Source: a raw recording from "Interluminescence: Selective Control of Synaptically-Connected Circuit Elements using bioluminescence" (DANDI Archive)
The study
The authors ask whether light made by a luciferase released from presynaptic neurons can act on an opsin in their postsynaptic partners. In PV-Cre mice, somatosensory thalamic neurons projecting to barrel cortex express a vesicle-targeted slow-burn Gaussia luciferase (hPOMC1-26-sbGLuc); cortical parvalbumin interneurons carry an excitatory opsin in one group of three mice and none in the other three.

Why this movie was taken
It is one of a set of per-animal recordings comparing the two groups. This is an opsin-positive male (step-function ChR2 C128S/D156A), 112 days old, under isoflurane. Barrel cortex is viewed through a saline-covered craniotomy with a recording electrode inserted; the electrical data are not shown. One grey panel, wide-field EMCCD imaging without excitation light. Brightness is light emitted as coelenterazine is oxidised, not a calcium or voltage signal; single cells are not resolved. The clip runs 0 to 1192 s in 150 frames, each averaging 8 raw frames (about 8 s). Coelenterazine was infused into the saline well from 76 to 196 s (logged times). Bright specks were replaced and the image smoothed; contrast is fixed, gamma 0.8. No motion or bleaching correction. Scale not recorded; the view may be rotated or mirrored.

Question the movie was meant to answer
Does light emission from the cortex change around the coelenterazine infusion, and if so when, where and for how long?

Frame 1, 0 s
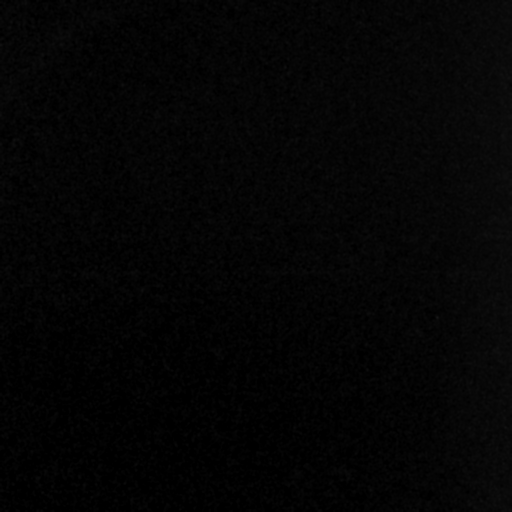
The system is a thalamocortical circuit in living barrel cortex. Somatosensory thalamic axons carry whisker signals into the cortex, where they excite principal cells and, strongly, parvalbumin interneurons, whose fast inhibition limits the cortical response. Here the thalamic neurons make sbGLuc, which the hPOMC1-26 sequence directs into vesicles, so that presynaptic activity should release it next to postsynaptic membranes. The luciferase emits blue light only while oxidising coelenterazine with oxygen. The parvalbumin cells carry a step-function channelrhodopsin that, in other work, stays open for minutes after light and so can sum a weak photon supply. If enough light crosses the synapse, these interneurons should depolarise and inhibit their neighbours. The movie can test only the first step, whether and where light appears; the opsin's effect would have to come from the electrical recording.

At 0 s, 76 s before infusion, the enzyme is presumably present but has no substrate, and the cortex is essentially dark as recorded. Strong brightening reveals only grain and a faint gradient rising toward one edge, with no patch resembling a terminal field; that gradient is probably stray light or camera background. This darkness does not mean the thalamic axons are silent, since without coelenterazine even released luciferase is invisible.

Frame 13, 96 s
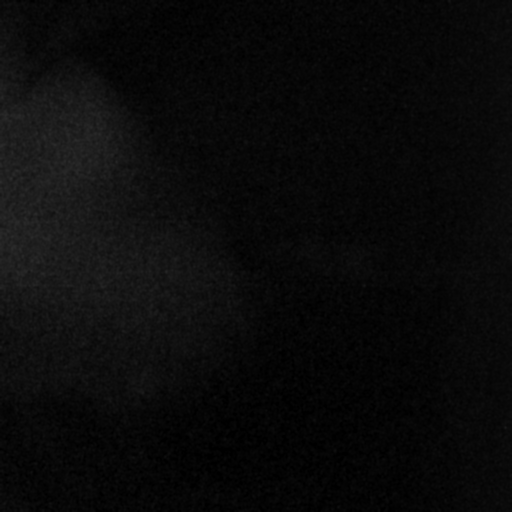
Coelenterazine has reached luciferase in or over the cortex, and light production has begun. The tissue stays at its dark baseline through 80 s, 4 s into infusion; at 88 s a faint glow enters along one edge of the view, and by 96 s it fills that side, with a lobed border and a much fainter separate patch beyond it. The opposite edge keeps its earlier faint gradient, supporting the view that this is background.

This onset about 12 s after infusion began, entering from one side, most likely reports substrate arrival, not a burst of thalamic firing. Diffusion to the main thalamic terminals in layer 4, several hundred micrometres down, should take minutes, so the first photons probably come from superficial axons or from enzyme already secreted or leaked near the surface and into the well. The lobed border could mark the incoming substrate, the exposed cortex or uneven enzyme. Spontaneous coelenterazine oxidation may add some light. Nothing here shows whether parvalbumin cells have responded.

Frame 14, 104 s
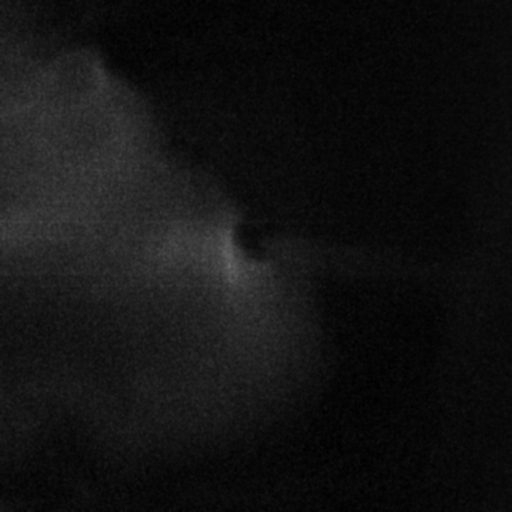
Coelenterazine is reaching more luciferase, and light output over the field rises nearly threefold in about 8 s while the infusion is still running. The glow brightens across the side where it began and spreads past its earlier lower limit. The diagonal upper border sharpens but stays nearly in place, so over this interval it could be either a fixed boundary, such as the craniotomy margin or an opaque object, or a substrate front briefly held up by the flow; the lower border behaves plainly like an advancing front. Flow through the saline well probably drives that advance, with diffusion into the cortex following.

The strongest emission is now a narrow ridge beside a dark notch on the border. The notch, faintly present at 96 s, may be the electrode or its shadow. If so, the ridge could be enzyme leaked from axons torn at the insertion, or substrate entering there; light reflected off the electrode is an alternative. Such a rise fits substrate supply better than synchronous thalamic firing, but the movie cannot separate them.

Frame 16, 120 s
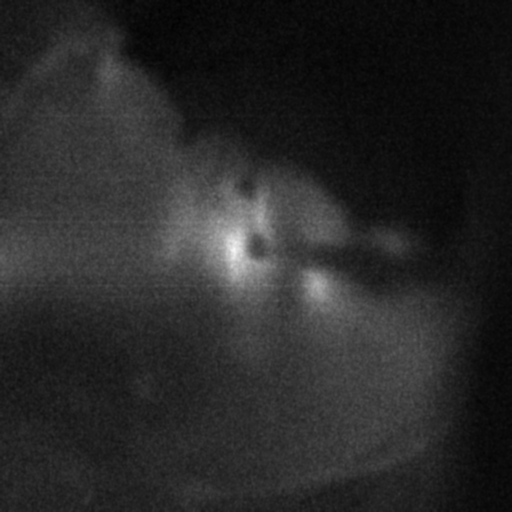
Coelenterazine is now reaching luciferase across most of the exposed area, and two kinds of light source are separating. The diffuse glow keeps advancing: by 112 s it passes the notch and forms a new lobe beyond it, and by 120 s it extends far to that side, ending below in a smooth curved edge that may be the rim of the well or craniotomy. The diagonal border also advances near the notch, as a substrate front would. Spread this fast suggests flow of substrate, perhaps with dissolved enzyme, rather than diffusion through cortex.

Against this moving glow, the ridge beside the notch brightens in place, and a second focus appears at 112 s and strengthens without drifting. These are probably local enzyme-rich sites, such as superficial thalamic axons or damaged tissue, although locally better substrate access could look the same. The dark band running from the notch between lit areas fits an electrode shaft blocking light, but is not proof of one.

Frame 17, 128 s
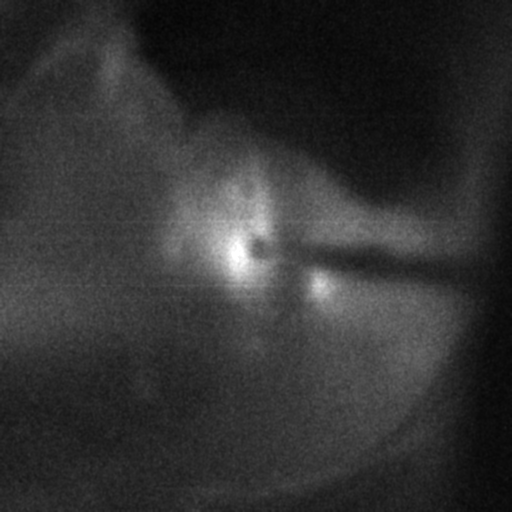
Coelenterazine is still spreading through the well, now along both sides of the dark band, while the brightest luciferase sites stay put. The lobe and the faint patch beyond it have merged into a continuous lit strip, and light now flanks the band nearly to the far edge. The band itself stays dark with straighter, sharper edges, which strengthens the electrode-shaft reading: an opaque object would stay dark as substrate fills in around it. A smaller dark spot near the ridge has largely filled in, so it was probably a late-supplied pocket rather than an obstruction.

On the side where light began, the diffuse band has shifted downward as a whole within 8 s. Such movement suggests that some of this light comes from flowing fluid, through dissolved luciferase or spontaneous coelenterazine oxidation, although substrate sweeping over fixed enzyme could look similar. The two foci brighten in place by at least a quarter to a third, about as much as the whole field, as tissue-bound or locally leaking enzyme would when substrate supply rises everywhere. Thalamic release still cannot be separated from substrate supply.

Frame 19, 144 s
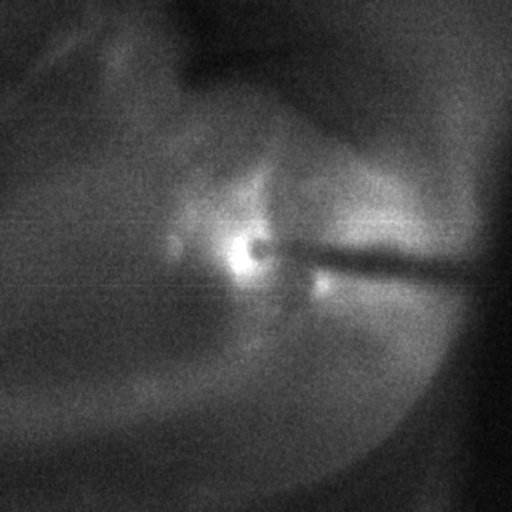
Coelenterazine is still being mixed through the well, while luciferase held at a few sites in or on the cortex keeps emitting in place. On the side where light began, the diffuse band moves on again and curves into an arc, and the area it leaves dims. Fixed slow-burn enzyme with steady substrate should have stayed lit, so this strengthens the view that much of the diffuse light is carried in the fluid, though a passing pulse of substrate could do the same.

The dark region beyond the diagonal border is filling from two sides, as the border advances into it and as light arrives from the rim side, so the border is mainly a substrate front rather than an anatomical margin. The curved lower edge does stay put, as a physical rim would.

The main focus by the notch brightens, and a small spot stands out on its outer side, while the second focus changes little. Beside the presumed electrode shaft, a broad patch nearly doubles in brightness, either enzyme-rich cortex or pooled luminous fluid. Neither pattern identifies synaptic release.

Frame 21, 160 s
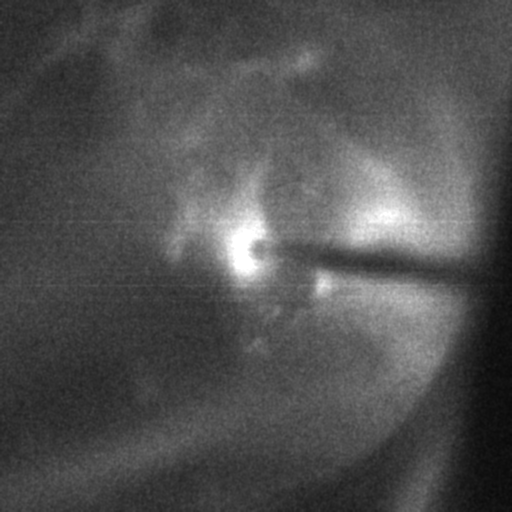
Coelenterazine has now reached the last dark part of the field, and luciferase fixed in place is standing out from the moving fluid. The dark region beyond the diagonal border fills by 160 s, as expected of a passing front. Meanwhile the arc keeps sweeping outward at a steady pace, about 1% of the field's width each second, far too fast for diffusion. It blurs near the shaft but keeps its strength farther out, so this plume is being carried more than diluted.

The broad patch beside the presumed shaft does not travel: it brightens around a peak that stays next to the shaft. This favours an enzyme-rich area of cortex over pooled fluid, perhaps a field of thalamic axons with substrate still diffusing in, though depth and layer cannot be read. The focus at the notch brightens and widens, while the second focus changes little. Faint small spots persist below the notch after the arc has passed, probably minor tissue-bound sources.

A streak appears outside the curved rim from 152 s, so fluid has crossed that edge or the surroundings are reflecting light. Synaptic release remains unresolved.

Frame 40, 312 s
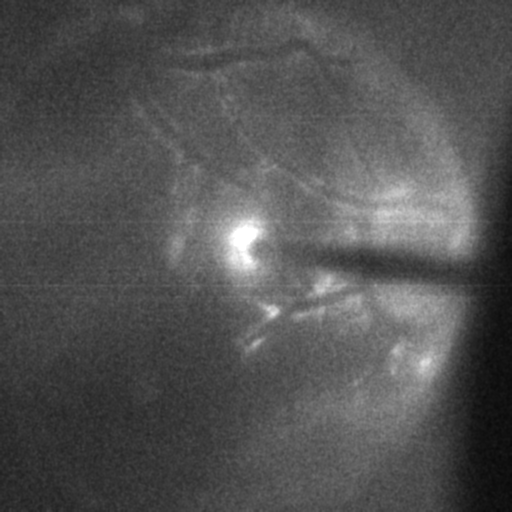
Light production is shifting from luminous fluid to the cortex itself. Output over the whole field keeps rising until about 232 s, 36 s after infusion ended at 196 s, then falls about 11% by 312 s, so substrate already delivered goes on meeting enzyme after the supply stops. The plume that had been pushed outward reverses at about 200 s, just as infusion ends, and drifts back across the side where light began until about 264 s before fading. That timing suggests the inflow had been driving it.

Meanwhile branching surface vessels emerge, first below the notch, then across the exposed cortex by 240 to 312 s. Their dark cores fit haemoglobin absorbing blue light emitted from tissue around or beneath them, although backscattered light from the well could also silhouette them. Bright margins flank several vessels, and new foci strengthen near the rim; probably coelenterazine is meeting enzyme along perivascular spaces or the pia.

The focus at the notch persists but loses its upward extension. The broad patch beside the shaft dims and resolves into vessel-aligned streaks, yet stays over twice as bright as cortex farther away, so passing fluid had brightened an area that also emits in place. This is compatible with luciferase in thalamic axons, but does not show synaptic release.

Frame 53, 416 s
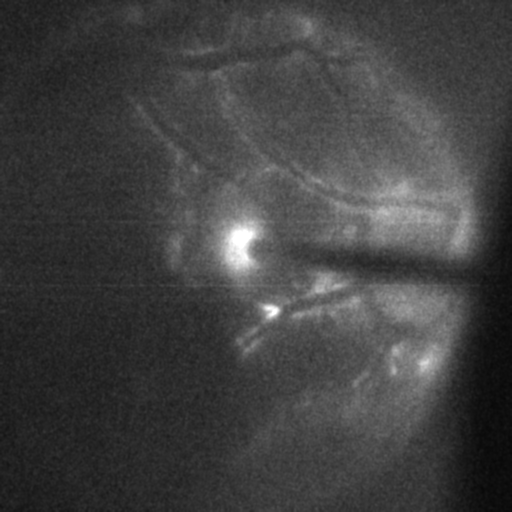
Light from the fluid in the well is fading while the cortex keeps emitting, so the tissue now dominates 220 s after infusion ended. The diffuse glow falls gradually, most clearly away from the exposed cortex, as expected if coelenterazine there is being consumed or diluted. Surface vessels become clearer as it falls. Had light from the well been silhouetting them, they should have faded with it, so this favours emission from cortex around and beneath them, with less overlying glare.

Paired bright lines along several vessels sharpen, and the spot at the vessel fork below the notch strengthens. Luciferase or its substrate is probably concentrated in perivascular or pial spaces, since a thalamic terminal field would not be expected to trace vessels, although haemoglobin absorption also shapes the pattern.

The main focus persists, curving around the presumed electrode tip. This fits enzyme leaked from injured axons or better substrate access there, though its peak is too bright in this display to judge small changes. None of this isolates synaptic release.

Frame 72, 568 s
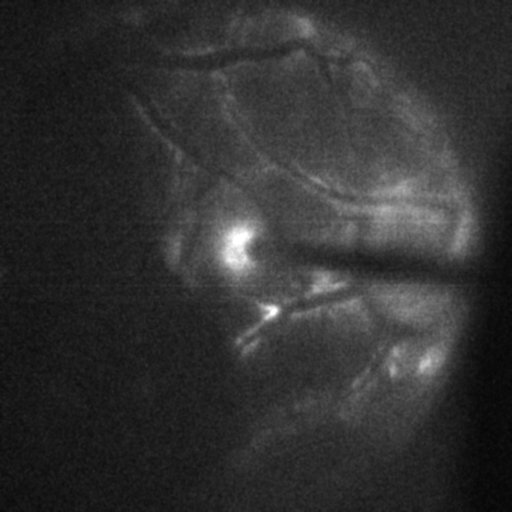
The cortex is still making light 372 s after infusion ended, in a slow decline with no new front or burst. The diffuse glow beyond the exposed cortex falls by about 40%, while the foci near the rim lose only about a tenth. The spot at the vessel fork behaves differently: it brightens until about 460 s, then starts to fall. That rise is a real gain against dimming surroundings, so substrate was probably still reaching enzyme there more than four minutes after the supply stopped. Tissue probably retains a reservoir of coelenterazine that fixed or trapped luciferase consumes slowly, whereas substrate in the well is used up or diluted.

With less glare, more vessels become readable: a dark one can now be followed toward the notch, and the paired lines near the rim lengthen. Since this accompanies the fading haze, I would credit much of the sharpening along vessels to lost glare, though not the brightening of the fork spot.

The focus at the electrode tip stays brightest and is now losing peak in both of its lobes. Such persistence could keep a step-function opsin lit, but shows neither synaptic release nor an interneuron response.

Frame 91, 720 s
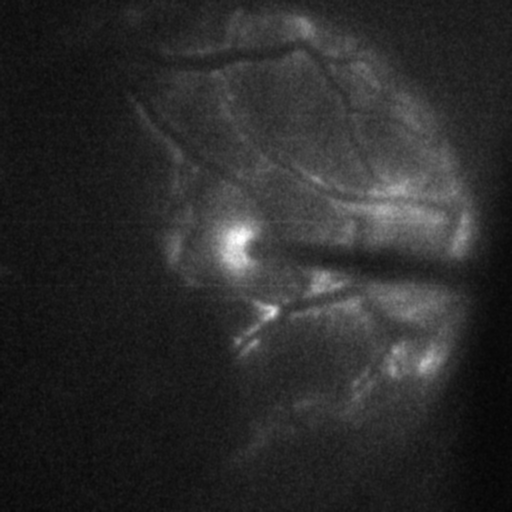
The cortex keeps making light 524 s after infusion ended, and emission now looks increasingly like it comes from within the tissue. The haze outside the exposed cortex keeps fading, while the areas between vessels largely hold their glow. Against that glow a thin vessel branch, barely traceable at 568 s, gradually darkens along its length down toward the bright perivascular lines. Haemoglobin in it is probably absorbing light from luciferase below. Loss of overlying glare is the simpler cause, but coelenterazine diffusing deeper and lighting tissue beneath the vessel would look the same; dilation is possible but unproven.

The local sources now diverge: the spot at the vessel fork loses about a fifth of its brightness, probably as its substrate is consumed, whereas the lobed foci near the rim lose only a few percent. The focus curving around the presumed electrode tip stays strongest, with a soft halo consistent with light scattered in tissue. No burst appears, so this sustained light reveals neither thalamic firing nor opsin activation.

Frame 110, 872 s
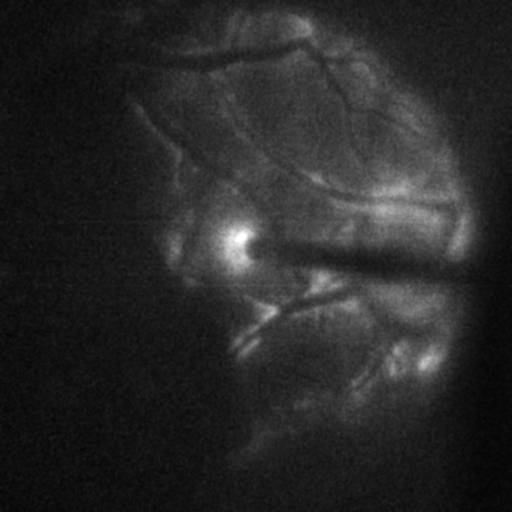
The cortex is still making light 676 s after infusion ended, but its brightest sites are now running down while the dimmer parenchyma between vessels loses little. The spot at the vessel fork falls furthest, continuing its earlier decline, and the focus curving around the presumed electrode tip loses intensity mainly in its lower lobe, leaving the upper one as the peak. Luciferase-rich sites would probably exhaust local coelenterazine fastest, although enzyme washout or inactivation would look the same. The foci near the rim fade only slightly, so supply or enzyme retention probably differs from site to site.

As the fork spot dims, the dark vessel can be followed through it between the paired perivascular lines, and fine side branches below the shaft are easier to trace. Reduced local glare over absorbing blood explains this without vessel dilation. The slow, unequal decay fits substrate chemistry better than changing thalamic activity, but does not exclude a release-dependent part.

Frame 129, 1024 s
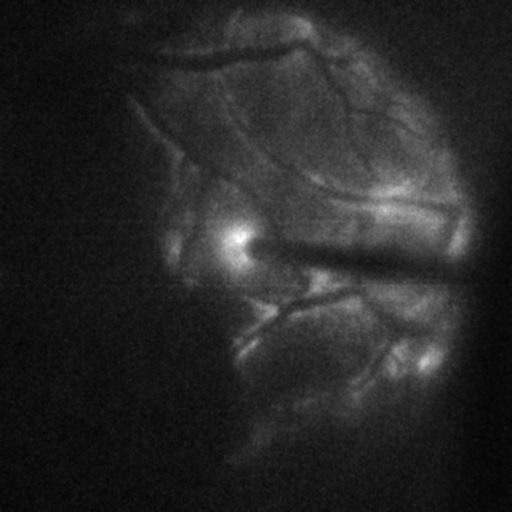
The cortex is still making light 828 s after infusion ended, and its sources are moving in opposite directions: the strongest sites keep running down, the parenchyma between vessels holds nearly steady, and tissue flanking the vessel near the rim above the shaft is brightening, by about 8% over this interval. The spot at the vessel fork and a small bright point on the long vessel above the shaft fade most, the focus at the presumed electrode tip loses a little peak, and the foci near the rim barely change. Substrate depletion or enzyme loss at superficial hot spots probably explains the falls.

The local rise needs either more substrate reaching enzyme beside that vessel or more enzyme arriving there. Coelenterazine still diffusing inward is a plausible reason for it and for the steady parenchyma; after about 15 minutes it could have reached layer 4, though scattering hides the depth.

A dark vessel passing beside the tip can now be followed closer to the shaft, as expected when glare over absorbing blood falls. With no burst or new front, the light shows no sign of a thalamic event, and steady vesicle release would look the same as residual enzyme.

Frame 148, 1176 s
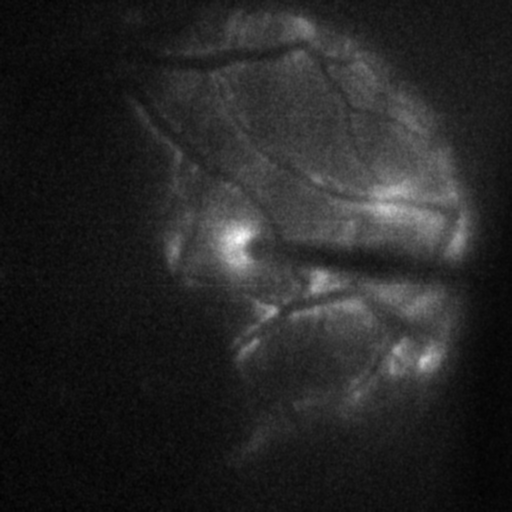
The cortex is still making light 980 s after infusion ended, with the parenchymal glow nearly steady and no new burst. The focus curving around the presumed electrode tip loses a little of its upper peak and becomes more even, while the fork spot and rim foci change little, so the fast depletion of hot spots is probably slowing. Tissue flanking the vessel near the rim above the shaft goes on brightening by a few percent, so local supply of substrate or enzyme has not ended everywhere.

The vessel passing beside the tip darkens slightly, and by 1152 to 1176 s can be followed to the shaft. It does not broaden, which gives no support to dilation; tissue on either side dims little, so light arising deeper beneath it or less overlying glare is more likely.

Near the end of the clip, the answer is that light began 12 to 20 s after infusion started, moved with fluid through the well, kept rising until shortly after infusion ended, then persisted across exposed cortex for more than 16 minutes. That supports prolonged luciferase activity, but not synaptic release or interneuron activation.

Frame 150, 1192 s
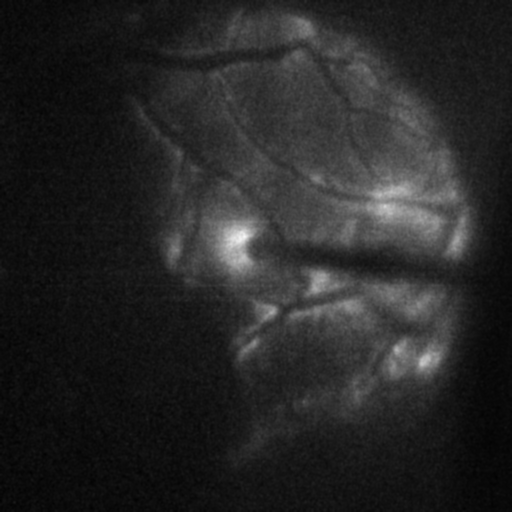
The cortex is still making light as the clip ends, 996 s after infusion stopped, and neither its output nor its sources have visibly changed over this interval. The focus at the presumed electrode tip, the perivascular lines and the rim foci stay in place at nearly the same strength, as expected if retained luciferase is slowly oxidising the remaining coelenterazine.

The vessels keep the same sharpness and darkness within frame noise, including the one beside the tip, so there is no sign of a vascular response or a loss of focus in these last seconds.

Light never returned to its dark baseline: the field still emits about a third of its peak, and that level has been almost flat for the last few minutes, so its full duration is unknown. The movie establishes a long-lived photon supply over the cortex; whether vesicle release contributed, or parvalbumin cells responded, needs the electrical data and the opsin-negative animals.

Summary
Thalamic axons carry whisker signals into barrel cortex and excite both principal cells and fast-spiking parvalbumin interneurons, which provide feedforward inhibition (PMC5479597). Here those axons carry vesicle-targeted sbGLuc, which emits only while oxidising coelenterazine, so light requires both enzyme and substrate. The cortex was dark from 0 to 80 s. Light entered from one side at 88 s, about 12 s after infusion began, and spread until about 160 s as moving fronts and plumes, best explained by fluid carrying substrate and probably some dissolved enzyme. The main plume reversed at about 200 s, as infusion ended at 196 s. A focus at the presumed electrode tip stayed in place. Output over the field peaked at about 232 s. By 240 to 312 s blood vessels stood out dark against glowing cortex. The surrounding haze then faded, leaving emission from exposed tissue that declined slowly and unevenly, nearly levelled off after about 950 s and was still about a third of peak at 1192 s. Retained enzyme slowly consuming residual coelenterazine probably sustained it. No burst suggested a thalamic event, although 8 s averaging would hide brief ones.

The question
Yes, light emission changes, and the movie answers when and where clearly but how long only partly. The cortex is dark through 80 s, emits from 88 s and peaks 36 s after infusion ends. At 128 s much of the light is a moving front in the well; by 312 s vessels and local foci show that exposed cortex contributes, and at 872 s light is largely confined to it. Emission outlasts infusion by at least 996 s, and its end is not seen because 1192 s remains well above baseline. In three other recordings of the set, two of them opsin-negative, light also peaked after the logged end of infusion and then fell slowly, so this time course does not need the opsin. The movie does not show whether this light comes from synaptic release, what depth it comes from, or whether parvalbumin cells respond.

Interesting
First, paired bright lines flank several vessels (312 to 1192 s), as they do in an opsin-negative recording. Enzyme or coelenterazine may collect in perivascular or pial spaces, where tracers in cerebrospinal fluid are known to enter the cortex (PMC6015107), though blood absorption also shapes the pattern. I am moderately confident. Histology for luciferase beside vessels, or a fluorescent tracer in the well, would test it.

Second, the strongest source curves around the presumed electrode tip. Other recordings, including opsin-negative ones, also have a bright source beside the presumed electrode, which points to the insertion rather than the opsin. Injured axons may leak enzyme, or the track may admit substrate; reflection could add light. The location is clear, the cause uncertain. Imaging before and after insertion, or moving the electrode, would separate these.

Third, sites follow different time courses. The spot at the vessel fork brightens until about 460 s and then loses half its light, the tip focus falls slowly, rim foci barely change late on, and tissue flanking the vessel near the rim above the shaft brightens by about a fifth between about 600 and 1190 s while nearby parenchyma stays flat. Image shift or focus does not explain that rise, so I am moderately confident in it. Local substrate depletion and continuing inward diffusion could explain the differences. Regional traces, a second coelenterazine dose and silencing thalamus would distinguish supply, enzyme loss and release.

